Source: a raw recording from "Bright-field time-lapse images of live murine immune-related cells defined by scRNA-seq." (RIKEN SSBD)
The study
The depositors filmed single live mouse cells, then isolated each with an automated cell picker and profiled it by single-cell RNA sequencing, which gave its type. One set covers three cell lines (T cell, leukemia, hematopoietic progenitor); another covers primary blood CD4+ T, CD8+ T and B cells.

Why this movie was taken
It is one of many recordings made to pair label-free images of live cells with a sequencing-defined type. This cell was assigned to the leukemia line; the lines were imaged as a mixture (inferred from the file name). No treatment, stimulus or control is recorded; medium, temperature and substrate are unknown. Single panel, greyscale transmitted light, Nikon Ti2-E, 20x objective, one focal plane, no fluorescent marker: brightness is optical contrast and depends on focus. 30 frames, 1 min apart, 0 to 29 min. Field 32 x 32 µm, enlarged 4x (bicubic) to 400 x 400 px, 0.08 µm per pixel, fixed contrast, no frames dropped or averaged. The crop appears re-centred on the cell in each frame (inferred), so travel cannot be read from position and surroundings may shift. Any other cell in view is of unknown type.

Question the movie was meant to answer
What do the shape, outline and internal texture of this cell look like over 29 min, and do they change? It was not chosen for any event and may be uneventful.

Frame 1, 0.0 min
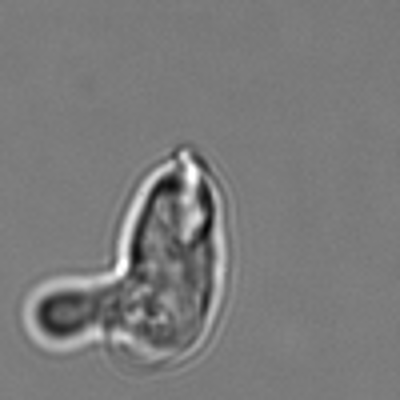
This is a single mouse leukemia-line cell, a transformed blood cell whose lineage is not recorded. Its shape is set by the actomyosin cortex beneath the plasma membrane. In leukocytes generally, actin polymerization pushes the surface outward, while myosin contraction raises internal pressure; where the cortex weakens or detaches, that pressure can inflate a smooth bleb. Without a label, contrast comes from refractive index and focus, so nucleus, vesicles and mitochondria cannot be securely told apart. The recording asks how far shape and texture vary over 29 min in a cell of sequencing-defined type, with no stimulus recorded.

The cell begins strongly polarized rather than round. Its body is about 17 µm long and 8 µm wide, tapering to a pointed end, and a blunt lobe about 6 µm long projects sideways from the opposite end. The lobe's smooth, rounded outline and scant internal granularity suggest a pressure-driven, organelle-poor protrusion, though a trailing uropod or a small attached cell is possible. Granules, probably vesicles or other organelles, gather in the body near its base. The bright ridge at the pointed tip may be a membrane fold or a contracted, adherent end. The body's thick bright rim gives way to a faint, thin contour around the end beside the lobe, reaching 1-2 µm past an inner bright edge. This could be a thin spreading margin or a tilted edge, so protrusion may not be limited to the tip; one frame cannot show which end leads.

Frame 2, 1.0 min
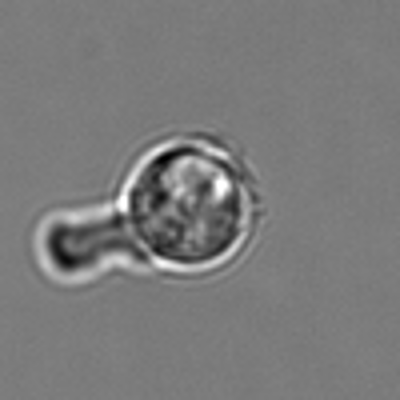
Within a minute the main body gives up its elongated polarity and rounds into a disc about 10 µm across, absorbing the pointed end. Myosin-driven cortical tension probably pulled the body toward a sphere once the tip let go or its supporting actin disassembled. A tapered body turned end-on would also look rounder, but tilt alone would not explain the gain in width from 8 to 10 µm. Short, fine projections on the side opposite the lobe may be membrane folds or retraction fibres left by this shortening. Granules now fill the disc, consistent with cytoplasm redistributing as the body shortened.

The lobe does not round up with it. It stays smooth and nearly granule-free, and has gained a waist behind its blunt tip. A fine contour now crosses its base: either a constricted neck, the body rim overlapping a lobe at another depth, or a boundary with a separate cell or fragment. The contour keeps the attached-cell reading open, and neither frame shows whether cytoplasm is continuous.

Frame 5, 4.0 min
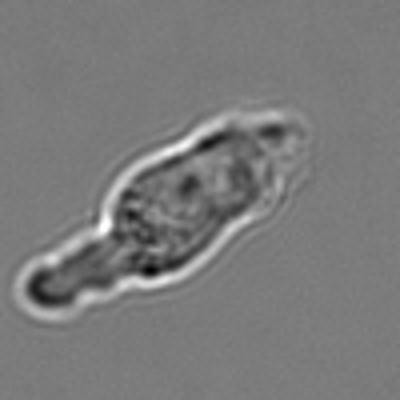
The cell rebuilds a front-rear axis, probably by renewed actin polymerization opposite the lobe. By 2 min the rounded body has stretched into a taper pointing away from the lobe; by 3 min that end has spread into irregular folds, and by 4 min it is a thin, low-contrast, ruffled margin, as expected of an actin-rich lamellipodium. The rounding was therefore a brief front collapse, not a lasting loss of polarity.

The contour across the lobe's base is gone by 3 min, and the lobe now lines up with a body about 8 µm wide, which favours one continuous cell over an attached neighbour. Lasting at least 4 min, the lobe fits a uropod, a myosin-rich trailing stalk, better than the bleb I first suggested, since blebs usually retract within a minute or two. Granules crowd at its base, where migrating leukocytes typically carry organelles behind the nucleus. The smoother mid-body may be that nucleus. Actual travel cannot be read in the re-centred crop.

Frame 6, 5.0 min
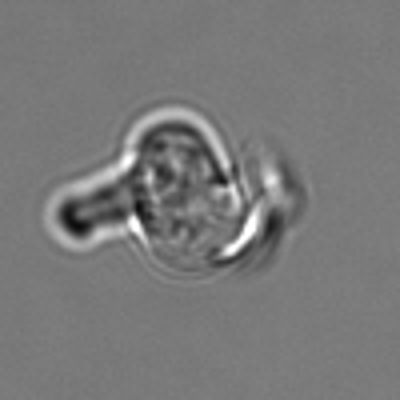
The cell dismantles its forward-pointing front for a second time while keeping its rear, so the front now looks like the unstable pole. Between 4 and 5 min the body shortens along the lobe axis and widens across it, to roughly 9 by 12 µm, while the lobe stays about 6 µm long, smooth and poor in granules. Its persistence through both collapses supports the uropod reading.

The front margin probably has not simply retracted. A blurred, folded sheet now lies beyond the body, behind a bright crescent, as expected if weakly attached lamellipodium lifted into a ruffle above or below focus; a passing cell fragment is possible. On one flank the thick bright rim has given way to a faint, thin contour, perhaps actin-driven spreading in a new direction, though a tilted edge could look similar. Granules still line the lobe's base but also scatter through the body, and the presumed nucleus can no longer be picked out.

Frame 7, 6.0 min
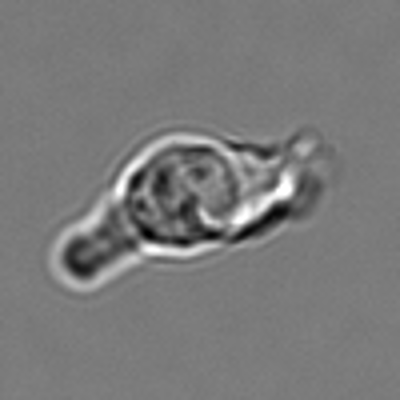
The cell re-forms a single front-rear axis by redirecting its unstable front, not its rear. The body narrows across that axis from about 12 to 9 µm, while a folded extension about 7 µm long now stretches forward, opposite the lobe. The flank that was faint and thin at 5 min has regained a thick bright rim, so its spreading was brief. Probably actin-driven protrusion became concentrated at one end while myosin-based cortical tension drew in the sides.

Dark-edged folds now join the body to the blurred sheet beyond it. This continuity favours lifted lamellipodium over a passing fragment, and means the 5 min "dismantling" was more a reorganization of the front than its loss. The lobe persists, swinging with the axis, as expected of a uropod.

A rounded contour now encloses much of the body's interior. It could be a large nucleus, or the thick cell body set off from its thinner front; dark granules within its outline in projection prevent a firm call.

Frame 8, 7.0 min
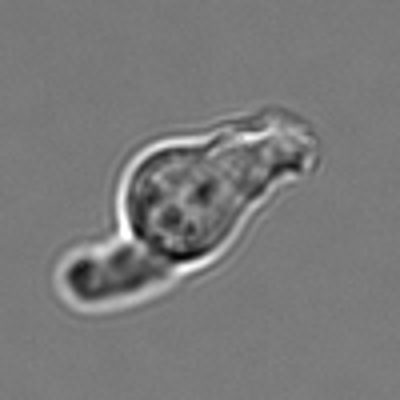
The cell keeps its front-rear axis and consolidates the front: the folded sheet becomes a tapering neck that ends in a compact ruffled margin. Overall length stays near 23-24 µm, so the front is being reorganized rather than extended. The neck now looks textured and continuous with the body, probably because cytoplasm has moved into it behind actin-rich ruffles. The blurred tip has come largely into focus, consistent with lifted membrane settling or being drawn in.

The rounded contour's forward edge has disappeared as body and neck merge. That favours a step between thick body and thin front at 6 min over a nuclear boundary, though a focus change could also hide a nucleus. Several dark spots about 1 µm across stand out in the body; they could be vesicles or nucleoli.

The uropod-like lobe persists and looks slightly longer, about 7 µm, with a sharp notch at one side of its base and patchier contrast inside. Its softer outline suggests that it lies at a different depth from the body, so this could be tilt rather than growth or organelle entry.

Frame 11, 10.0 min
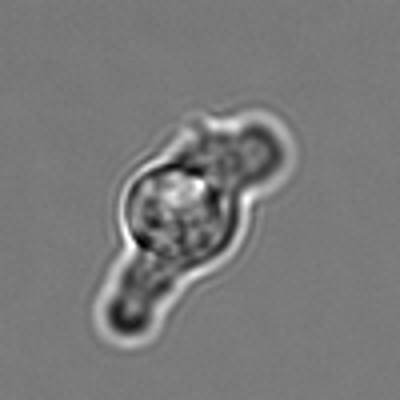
The cell replaces its thin, spreading front with a thick, rounded one while keeping its uropod, its third front collapse in 10 min. At 8 min the front is a faint, ruffled sheet, as expected of an actin-rich lamellipodium. By 9 min the body tapers into it and one edge is folded into a sharp ridge. By 10 min the sheet has given way to a smooth, blunt lobe about 4-5 µm across, and the body has rounded to about 9 µm. Probably the lamellipodium lost its grip and cortical contraction pushed cytoplasm forward into a bleb or lifted pseudopod; its blurred, haloed outline suggests it sits off the body's plane. The bright patch near its base may be a lensing effect of the thicker body.

At 8 min dark granules cluster toward the uropod and the front half is smoother, which favours vesicles over nucleoli. A ring-like structure straddles the uropod's base at 8 min, and grainy texture fills its neck afterwards, so organelles probably enter it and cytoplasm is continuous.

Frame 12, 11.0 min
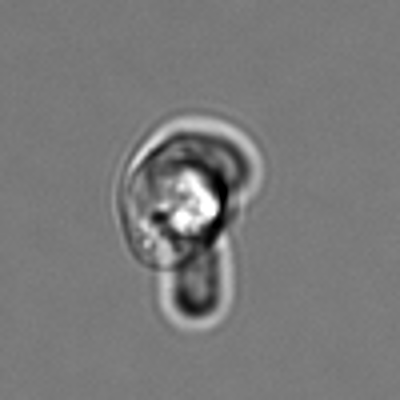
The cell shortens sharply and appears to move its spreading activity to one flank, while the uropod persists. Its end-to-end span falls from about 23 to 17 µm as the blunt front lobe is drawn against the body, becoming a curved cap that wraps around it. Myosin-driven contraction probably pulled the lobe in, piling cytoplasm into a thicker centre. The much stronger bright core and dark crescent fit lensing by such a mound, though tilt or defocus could contribute.

On the opposite flank, the thick bright rim gives way to a thin, faint contour with granules inside it, resembling the brief flank of 5 min. This is probably a flatter, actin-driven margin, so protrusion may again be changing direction.

The thin contour crosses the uropod's base, suggesting overlap at different depths, which may also explain the line seen at 1 min. The uropod remains about 6 µm long but looks smoother, so any organelle entry at 8-10 min was limited, reversible or is now out of focus.

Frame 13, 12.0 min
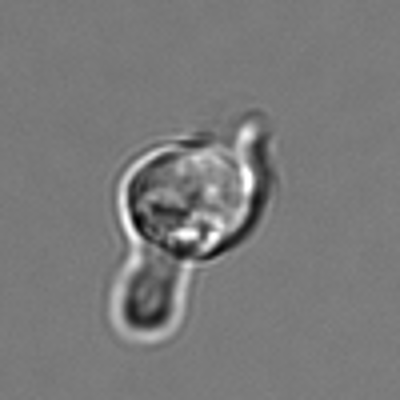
The cell rounds its body and abandons the brief flank spreading, while its former front becomes a thin, raised fold. The broad cap of 11 min is gone. In its place a ridge about 1 µm thick hugs one side of the body and ends in a free tip 2-3 µm beyond it. Its paired bright and dark edges fit a membrane ruffle seen nearly edge-on, probably actin-rich lamellipodium folded back after losing its grip, though a small pseudopod could look similar.

The opposite flank has regained a thick bright rim, so the redirected protrusion suggested at 11 min did not last. Cortical tension probably drew it in, leaving a body about 9-10 µm across. The intense bright core has dispersed, consistent with the thick mound relaxing or leaving focus.

The uropod persists at about 6 µm and tilts to a new angle, with bright and dark granules gathered at its base. The body rim still crosses that base, so overlap or a constricted neck remains possible.

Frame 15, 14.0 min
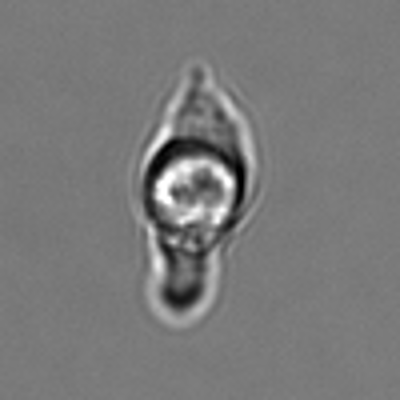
The cell rebuilds a front opposite its uropod, then contracts behind it. By 13 min the raised fold has become a ragged, ruffled extension and total length has risen from about 19 to 24 µm. By 14 min a smooth, tapered front about 6 µm long replaces it, while total length drops back to about 21 µm and the body's projected area falls by roughly an eighth. Probably actin-driven ruffles were first thrown up, then merged or were drawn in as cytoplasm filled behind them; the taper's faint interior texture fits a thin layer of cytoplasm.

The body narrows to about 8 µm and regains a bright core behind a dark crescent, consistent with cortical tension heaping it into a thicker mound behind the thin front. As at 11 min, the core appears while the cell shortens and its projected area is small, which fits lensing by a taller body; defocus remains possible.

The uropod briefly looks knobby, then smooths. Granules stay packed at its base. The body's dark rim crosses that base at 13 min and an arc still does at 14 min, even though one flank runs smoothly into the uropod, so a constricted neck, a depth step or an attached cell all remain open.

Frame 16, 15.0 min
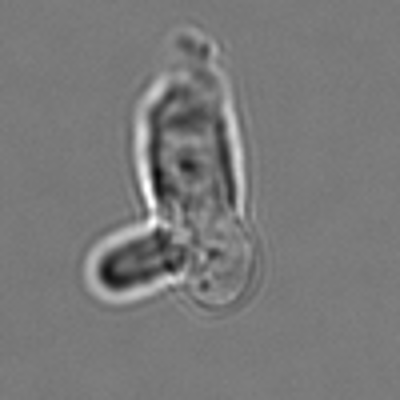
The cell stretches at both ends, and its clearest spreading is now beside the uropod rather than opposite it. Excluding the uropod, the body lengthens from about 15 to 22 µm and its projected area grows by about 40%. Next to the uropod's base, a rounded margin about 5 µm wide now has a thin, faint contour and scattered granules, probably a flattened, actin-driven lamella that cytoplasm has entered. Fainter, narrower margins bordered the uropod's base at 0, 5 and 11 min, so this site has probably spread before, though less far. A bleb is possible, but the granules fit that less well. The opposite end narrows to a small, knotted tip, perhaps a remnant of the old front, hinting at reversing polarity.

The bright core is gone, consistent with the thick mound flattening as the cell elongates, or leaving focus.

The uropod-like lobe keeps its general size but swings by roughly 65°, ending nearly perpendicular to the body, perhaps pushed aside by the new margin. Sharp notches now flank its base, keeping the attached-cell or fragment reading open.

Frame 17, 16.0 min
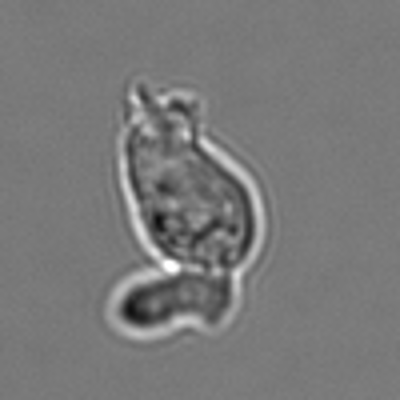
The cell withdraws the lamella beside its uropod and returns to a single axis, so the polarity reversal I suggested at 15 min did not follow through. The faint, granule-filled margin is gone and a thick bright rim bounds both flanks. Cortical contraction probably pulled that cytoplasm back, shortening the body from about 22 to 15 µm and widening it to about 10 µm. Opposite the lobe, the knotted tip becomes a spike and a curled fold, probably actin-rich ruffles, so this pole remains active.

Dark granules and a short rod-like structure crowd the rear of the body, consistent with organelles swept back with the lamella.

The lobe now bends across that rear and spans about 9 µm, perhaps by extending or absorbing some of the withdrawn margin. A broken bright line separates it from the body, and granules stop there. This could be a constricted junction or a step in depth, but it keeps an attached cell or fragment possible.

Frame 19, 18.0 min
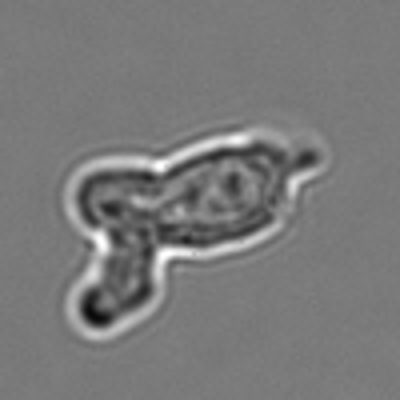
The cell opens two competing fronts, then keeps one, turning its axis without giving up the uropod. At 17 min the body flattens into a triangle whose two forward corners lie about 17 µm apart. The concave edge between them suggests a cortex stretched taut between two adhesive or protrusive ends. By 18 min the body, now about 8 µm wide, points along one arm, which keeps a short dark tip; the other has apparently rounded into a thick-rimmed lobe beside the uropod. Probably actin assembly persisted in one arm while myosin contraction drew in the other.

Granules and short rods line up toward the uropod's base at 17 min, and texture runs into it without a dividing line. That continuity makes the attached-cell reading revived at 16 min less likely; the earlier line was probably a constriction or depth step.

At 18 min a curved contour encloses a region with dark spots in the main body. A nucleus with nucleoli is possible, but a fold or thickness step could look similar.

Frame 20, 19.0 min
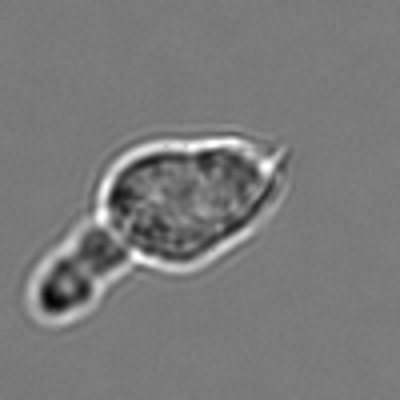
The cell gathers its bent body into one compact mass and realigns it with the uropod, ending the competition between fronts. The rounded side lobe left at 18 min merges into an ovoid body about 9 µm wide and 13 µm long, and projected body area falls by nearly a fifth, probably drawn in by myosin-driven cortical tension. At the front, the short dark tip gives way to a thin spike with a bright base, perhaps a folded ruffle or a retraction fibre from a front losing its hold, so no broad lamellipodium is evident now.

The uropod, about 8 µm long, swings into line and develops a waist behind a dark, rounded end. A thin line again crosses its base, and granules crowd on the body side. Similar lines accompanied body shortening at 1, 11 and 16 min but also showed at 2, 6 and 13 min while a front was extending. They were absent when the body was spread widest, at 3-4, 15 and 17-18 min. A compact, thick body therefore goes with the line better than shortening does, which favours a constriction or depth step; an attached cell remains possible.

The curved contour of 18 min has vanished as the side lobe merged, favouring a fold over a nuclear boundary, though refocusing could also hide a nucleus.

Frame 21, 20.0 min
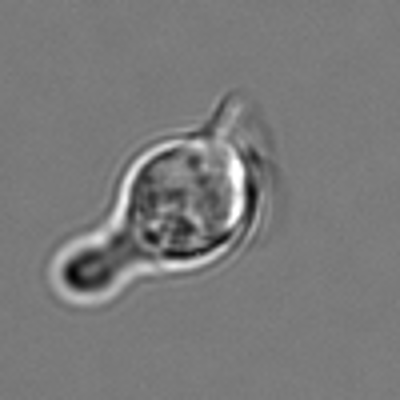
The cell finishes rounding its body while opening a thin new front, so cortical contraction and protrusion run side by side. The body shortens from about 13 µm to a near-circular 10 µm, probably under myosin-driven tension. Opposite the uropod, the short spike becomes a stalk-like fold about 4 µm long, and a faint, blurred veil spans from it around the body's front. This probably marks an actin-rich lamellipodium, seen edge-on at the fold and nearly flat elsewhere, so the 19 min spike was more likely a folded ruffle than a retraction fibre. The intense bright crescent behind the veil, as at 5 min, fits a steep step from thick body to thin sheet, though defocus could contribute.

The uropod persists at about 7 µm. Its flanks now sweep smoothly into the body where notches stood, favouring one cell, and the fainter line across its base again accompanies rounding. Granules cluster on the uropod side, leaving the front half smoother with a few dark spots.

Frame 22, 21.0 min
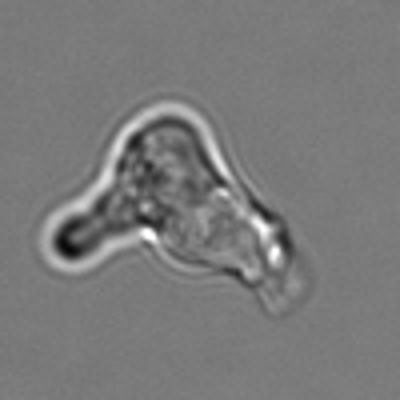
The cell breaks its rounded shape and opens a new front turned about 100° from the 20 min stalk-like fold, which is gone. In one minute the compact 10 µm body becomes a bent form about 19 µm long, ending in a faint, pleated fan roughly 4 µm wide, as expected of actin-rich lamellipodium. The veil, which reached round toward this side, was therefore probably the more productive part of the earlier front.

Behind the fan, the forward half of the body has a thin contour and fine texture, while the rear bulge keeps a thick bright rim. This suggests that cytoplasm is flowing from a thick cell body into a flatter, spreading region, perhaps driven by rear cortical contraction.

The uropod keeps its length, near 7 µm, and its direction, but now joins the body at a sharp angle, so the front has turned without the rear. Granules run into its base, and the line across it has vanished as the body spreads. This strengthens the one-cell reading and the link between that line and a compact body.

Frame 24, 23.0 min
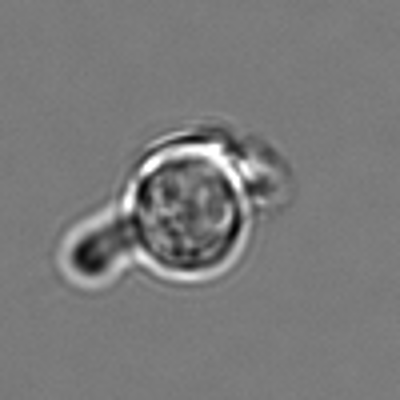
The cell gives up its new front and rounds again. By 22 min the pleated fan has crumpled into ragged folds against a body shortened from about 19 to 12 µm. By 23 min the body is a near-circular disc about 10 µm across, with a blurred tuft beside it and a thin fold hugging the adjoining flank. Probably the actin-rich lamellipodium lost its hold, myosin-driven cortical tension rounded the body, and leftover membrane lifted into ruffles. The thick, bright rim fits a taller, more spherical body, though defocus could add to it.

The uropod survives, at about 8 then 6 µm. At 22 min its flanks flow into the body, with granules in its neck. At 23 min the body's dark edge crosses its base while the bright rim stops there, again linking that line to rounding and favouring one cell. Granules now scatter through the disc, so rounding disperses the rear cluster without erasing the rear pole.

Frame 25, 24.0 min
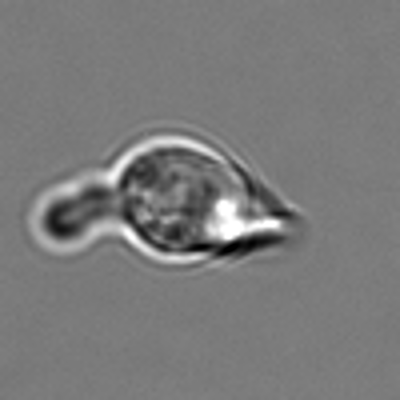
The cell leaves its rounded state within a minute and builds another front opposite the uropod, so rounding is again only a pause between protrusions. The 10 µm disc becomes a teardrop about 15 µm long, and the blurred tuft and flank fold of 23 min are replaced by one pointed front. Probably actin assembly revived in those ruffles and was gathered into one tip. The body's curved edge still shows behind a straight-edged, smooth triangle, as expected of a thin sheet stretched between thick cell body and tip.

One side of the front carries a paired bright and dark ridge, probably sheet folded up along its edge. The intense patch at its base fits lensing where the fold meets the thick body, though defocus could contribute.

The uropod stays about 7 µm long and its flanks sweep into the body. The dark line across its base has faded but not gone, consistent with its link to rounding. Granules lie mostly in the rear half, suggesting they are regathering there.

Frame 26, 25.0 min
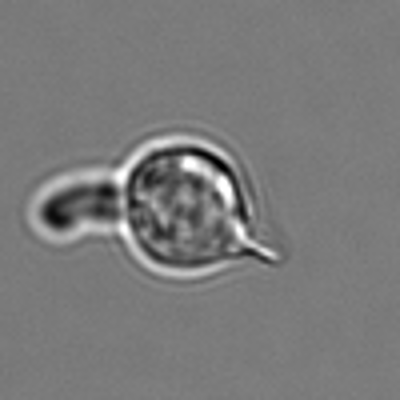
The cell loses the front it had just built and rounds again, keeping its rear pole. The thin triangular sheet of 24 min disappears and the body shortens from a 15 µm teardrop to a disc about 10 µm across. Only a stiff-looking spike about 3 µm long remains, swung to one side of the old tip. Probably the actin-rich sheet lost its hold and myosin-driven cortical tension drew it in. The spike could be its folded edge, given the paired bright and dark ridge there a minute earlier, or a retraction fibre still anchored at its end.

A bright crescent now lines the front flank with no clear sheet beyond it, so this feature need not mark a step to a thin lamellipodium, as I argued at 20 min; a rounded, thick edge or a pressed-back fold could produce it.

The uropod stays about 7 µm long and curves along its length. The line across its base is complete again, its link to rounding holding. Granules spread through the disc, so their rear gathering did not continue.

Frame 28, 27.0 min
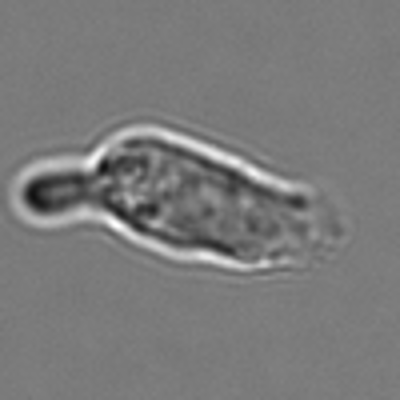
The cell turns its rounded state into the broadest, best-aligned front-rear axis in several minutes, first activating the front and then reshaping the body. At 26 min the body is still a 10 µm disc, but the spike has become a forked, cupped fold about 5 µm across, as expected of actin-rich ruffles. This makes the spike more likely a fold of active membrane than a retraction fibre.

By 27 min the body is about 20 µm long and 8 µm wide, ending in a faint, crumpled sheet that is probably lamellipodium. The projected body area grows by about a third, so the cell has probably flattened, with cytoplasm flowing forward behind the sheet and membrane folds helping to supply surface. The bright crescent is gone, in keeping with a lower, less lens-like body.

The uropod, about 6 µm long, straightens into line. Granules regather at its base, and the dividing line, still complete at 26 min, disappears as the body elongates, again favouring one cell. The smoother mid-body could hold the nucleus, but no boundary is clear.

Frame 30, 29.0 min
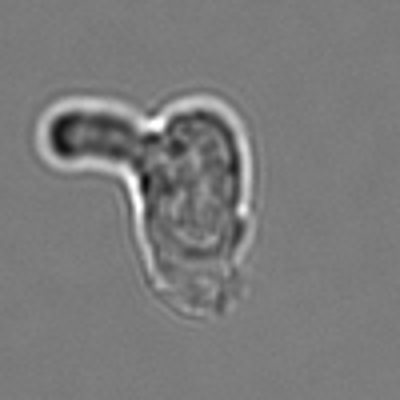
The cell turns sharply by abandoning its broad 27 min front and promoting a new one on its flank. By 28 min the body has shortened from about 20 to 13 µm, and the thin sheet at its end has given way to a thick-rimmed, rounded cap, probably drawn in by myosin contraction. In the notch beside that cap, a small pleated fan appears, as expected of actin-rich lamellipodium. By 29 min the body, about 18 µm long, points toward the fan's side and ends in a faint, ruffled sheet, while the cap has been absorbed. A curved contour behind the sheet probably marks the step from thick cell body to thin front; a nuclear edge is possible.

The uropod lengthens from about 6 to 8 µm and now stands nearly perpendicular to the body. One flank still sweeps smoothly into the body and granules remain near its base, favouring one cell. Across 29 min the rear thus endures while fronts repeatedly fail and re-form, a polarity that persists without a recorded stimulus.

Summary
This leukemia-line cell repeatedly rebuilds its front around a more durable rear. Probably actin assembly drives thin, ruffled sheets outward, while myosin tension rounds the body when they lose support. No marker shows either protein. The body collapses from a taper to a 10 µm disc at 1 min, then regains a thin front by 4 min. Fronts are remodelled or lost around 5, 10-12, 19-20, 22-23, 25 and 28 min, with renewed elongation at 6-7, 13, 15, 21, 24, 27 and 29 min. Thin margins border the lobe at 0, 5 and 11 min; the widest spreads there at 15 min and is gone by 16 min. At 17 min two fronts compete and by 18 min one dominates.

A smooth lobe, about 5-8 µm long, is present in every frame and is probably a uropod. Granules often gather at its base and disperse when the body rounds. An attached cell or fragment is less likely but not excluded, and net migration cannot be read.

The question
The movie answers clearly for shape and outline, and partly for internal texture. The cell changes within single minutes: a tapered body with a side lobe at 0 min, a disc at 1 min, a necked form at 7 min, a long body with a granular side margin at 15 min, a bent form with a pleated fan at 21 min, and a ruffled front at 29 min. Projected body area ranges from about 95 to 155 µm². Thick cell body keeps a bright rim; spreading margins have faint contours. Granules shift between clustered and scattered, but focus and thickness also alter texture, and no nucleus is securely identified. One cell cannot show what is typical of its line: of two sibling leukemia-line recordings, one also elongates, ruffles and often carries a dark-tipped knob at one end, while the other loses an early lobe within about 4 min and then stays mostly round with small ruffles.

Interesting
1. The lobe holds its direction better than the front does, but it is not fixed. Over all frames it ranges through about 100° and the front through about 190°; typical one-minute changes are about 11° and 20°. The lobe's largest swing, about 65° at 14-15 min, argues against rigid anchoring, though a pivot on the dish is possible. Confidence is moderate for the pattern, low for anchoring. Uncropped tracking, interference reflection imaging and uropod markers (phosphorylated ERM proteins, CD44) would test this.

2. Fronts usually fail within a few minutes without a recorded stimulus. Some primary human leukemia cells also polarize spontaneously in culture (PMC7010256). In T cells, microtubule loss destabilizes the uropod and causes frequent turning (PMC2808253); here the front turns although the lobe persists. Weak adhesion or excitable actin signalling could explain that. Confidence is high for instability, low for cause; one-minute sampling may miss cycles. Faster imaging with an F-actin reporter on adhesive and non-adhesive surfaces would separate them.

3. A line crosses the lobe's base when the body is compact, whether rounded (1, 11, 23, 25-26 min) or starting to extend (2, 6, 13, 24 min), and is absent when the body is spread widest (3-4, 15, 17-18, 27 min). It also vanishes at 22 min in a compact body, so the link is not strict. A constricted neck or depth step could explain it. Confidence is moderate for the association, low for mechanism. A membrane dye with z-stacks, plus photobleaching of cytosolic GFP, would test continuity and exclude an attached neighbour, which could also contaminate the sequencing.

